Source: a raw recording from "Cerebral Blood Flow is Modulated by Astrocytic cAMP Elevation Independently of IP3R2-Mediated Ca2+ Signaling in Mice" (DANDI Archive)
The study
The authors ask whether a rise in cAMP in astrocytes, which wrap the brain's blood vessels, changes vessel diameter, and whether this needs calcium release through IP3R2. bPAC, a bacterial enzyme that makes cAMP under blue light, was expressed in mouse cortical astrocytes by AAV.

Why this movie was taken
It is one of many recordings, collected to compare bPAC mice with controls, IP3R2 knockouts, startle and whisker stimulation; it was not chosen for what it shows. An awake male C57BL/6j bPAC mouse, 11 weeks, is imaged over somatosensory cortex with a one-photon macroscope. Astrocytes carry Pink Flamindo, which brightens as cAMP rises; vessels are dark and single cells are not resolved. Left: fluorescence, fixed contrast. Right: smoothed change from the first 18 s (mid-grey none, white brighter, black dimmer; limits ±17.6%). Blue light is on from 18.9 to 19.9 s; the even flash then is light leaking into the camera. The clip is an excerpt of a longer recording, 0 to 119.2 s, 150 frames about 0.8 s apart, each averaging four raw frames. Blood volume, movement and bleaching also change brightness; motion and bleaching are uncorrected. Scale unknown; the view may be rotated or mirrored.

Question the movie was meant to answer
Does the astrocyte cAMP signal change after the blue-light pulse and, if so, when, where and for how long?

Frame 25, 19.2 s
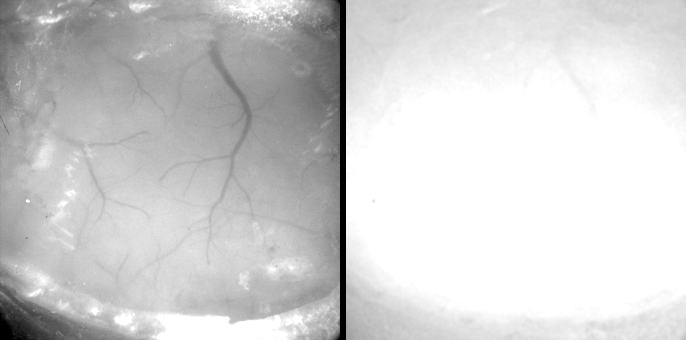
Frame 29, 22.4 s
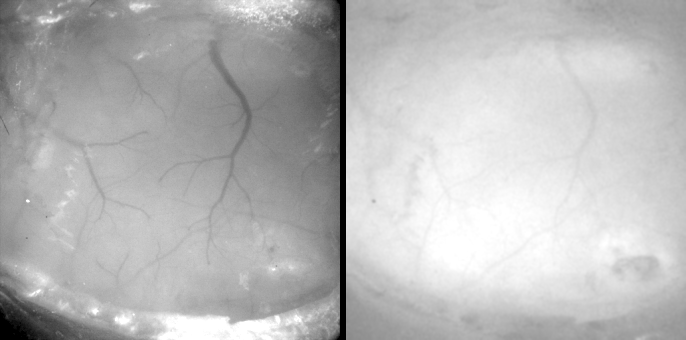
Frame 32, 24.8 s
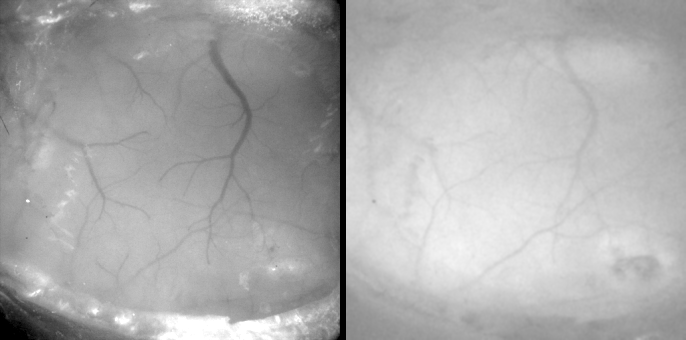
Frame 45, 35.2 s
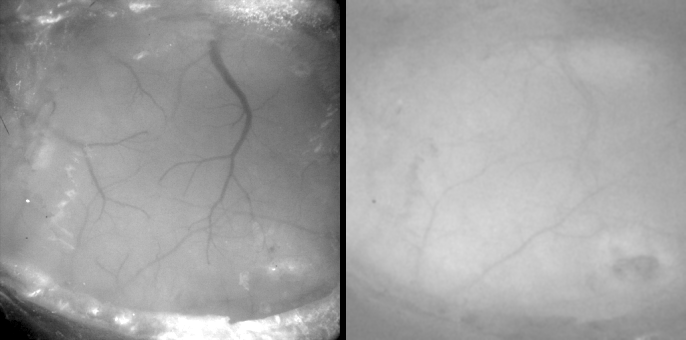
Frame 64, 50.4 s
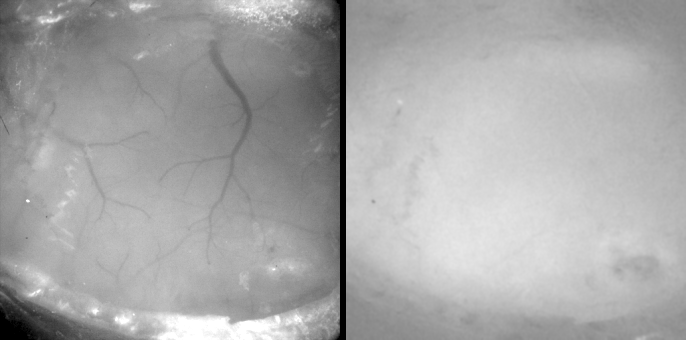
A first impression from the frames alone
Two crossing vessel sets darken together after the pulse, then separate: tree branches recover while the slender vessel stays dark. Seen: at 23.2-30.4 s the neighbouring tree's branches and a slender vessel crossing them are both dark in the change map. At 35.2-36.8 s the tree's branches have nearly vanished there, while the slender vessel and the oblique vessel remain clear. They weaken only around 44 s. Because the two sets cross in the same patch, focus, illumination, sensor level and tissue brightness are nearly shared, so these are weak explanations for the difference. Inference: the slender vessels may be arterioles that stay dilated while astrocyte cAMP is high, and the tree a vein that fills only briefly. The response itself could then sort arteries from veins in a one-photon view that does not show vessel type at rest. Vessel type is unproven, and arousal or direct blue-light dilation remain possible causes.

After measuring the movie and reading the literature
Crossing vessels part ways after astrocyte cAMP pulse
After a flash of light raises cAMP in a mouse's astrocytes, conspicuous surface vessels darken and largely recover within about 15 seconds, while faint vessels crossing them stay dark for as long as the tissue around them stays bright; this may separate veins from arteries, but vessel type and lasting dilation were not tested.

What could not be tested comes first: no recording here shows flow direction, a vessel-wall label, diameter at adequate resolution, or an inert protein. Artery, vein, dilation and oxygenation are therefore inferences.

What is seen is firm. Conspicuous branching trees and faint vessels cross in one patch. After the pulse both look darker against the brightened tissue, and then they part. At the crossing the tree keeps 34% of its early darkening by 34-38 s and the slender vessel 88%; motion correction leaves this intact. Sorting every traced stretch only by its contrast at rest, 11 of 11 faint stretches keep 0.63-1.10 and 19 of 19 dark ones keep 0.22-0.58, with ten stretches counted in two recordings of one mouse. Pixels chosen by early darkening show the same gradient in all four bPAC recordings. The traced split is clear in two mice; in the third (224) the gap is 0.63 against 0.58, essentially none. The faint vessels do not simply fade at 44 s, and the upper tree recovers incompletely and redarkens in the repeat recording.

Neither control shows a comparable lasting split, though one candidate vessel keeps a tiny darkening near noise. In the other control one of two slender vessels darkens for five or six seconds without tissue brightening, so light or arousal alone may supply the first seconds.

The tree's recovery needs a vascular change, because tissue is still about 10% brighter. Clearing by better-oxygenated venous blood fits better than a vein emptying, since the trunk does not narrow, but clearing from centre to edge appears in one of two recordings.

The faint vessels' persistence is ambiguous. In most, darkening per unit of tissue brightening stays nearly constant. Dilation following cAMP would do that; so would an unchanged artery under light that does not respond to cAMP. Against fixed shading, four of four faint stretches darken two to three times more in one recording than in the other, but dark stretches also differ, by 1.3-2.0 times. I put shading as the main cause at 40% and true dilation beyond 30 s at 50%. The crossing does not remove shading, because it depends on each vessel's own depth and covering.

The source's title already claims that astrocyte cAMP modulates blood flow; its text was unavailable. Using functional responses to help pick artery and vein is established. What remains is a useful by-product, a cAMP movie that brings out faint, probably arterial, vessels. Plasma-label imaging with an inert red protein would settle the cause.

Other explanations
1. Static shading: light over an artery that does not respond to cAMP makes it look darker whenever tissue brightens. Fits the near-constant ratio and the absence in controls; does not fit the 2.1-3.1-fold difference between two recordings of the same vessels. It does not explain tree recovery, which needs a vascular change of its own. About 40% as main cause of the lasting darkness.
2. First reader's version (arteries stay dilated; veins fill and empty): first half open, second half weakened because the trunk does not narrow; fitted width is a poor gauge when the core flattens. About 20% in full.
3. Arousal or direct blue-light dilation: one control vessel darkens for about 5-6 s. Could supply the first seconds; about 10% for the lasting part. Two controls, both female; the main mouse is male.
4. Motion, focus, display: drift small, effect repeats, neighbours in one patch differ. Under 5%.
5. Faint vessels are deep or dural veins: not tested, about 15%.

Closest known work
Nearest opened: PMC11931294. Awake mice, low-power imaging at four wavelengths; picks 'whisker artery' and 'whisker vein' from morphology plus principal components of the oxy/deoxyhaemoglobin response. Same: functional response helps tell pial arteries from veins. Differs: whisker and locomotion responses, reflectance, no astrocyte drive. Left as new: the split in a single-colour cAMP fluorescence movie after an astrocyte cAMP pulse, with vessel type still unproven.
PMC12119086 (opened): vessels change the fluorescence of an inert protein through volume and oxygenation; same optical cause, no vessel sorting in the passages read.
PMC10487464 (opened; shares authors Vittani and Hirase): optogenetic astrocyte Gq/calcium did not dilate arteries; a contrasting drive.
PMC7657412 (opened): sorts vessels, bleeding and cortex by slow haemodynamics, not arteries from veins.
PMC6981284 (opened): astrocyte cAMP imaging; no match for vessel, blood or hemodynamic.
PMC9780254 (not opened, abstract): astrocyte calcium sustains late arteriole dilation.
From memory, a lead only: Drew et al. 2011, fast arteries and slow veins; not found.

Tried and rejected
- Motion: split survives correction.
- One offset shared by all vessels: rejected, since trees recover while tissue stays bright.
- Diameter of faint vessels: depth doubles (oblique 1.39 to 2.83%) with little width change (3.45 to 3.60 px); near the resolution limit, so no diameter claim. Fits of the right oblique stretch failed in places.
- Centre-before-edge clearing of the trunk as general: rejected, seen in 242, not in 243.
- My by-eye artery label in 224: withdrawn; stretches are now sorted by resting contrast only. Still, many faint stretches were found because they darkened, so the traced set is not a random sample; the pixel test selects on separate frames, but its faintest bins may include non-vessel pixels.
- Processing: averaging four raw frames, resizing and 8-bit gamma display can soften depth and width but act alike on neighbours and cannot give crossing vessels different time courses; flash frames were left out. The excerpt starts at raw frame 231 and ends at 119.2 s, so earlier pulses and final recovery are unseen. Bleaching is uncorrected but cancels in vessel/flank contrast unless vessel and flank bleach differently.

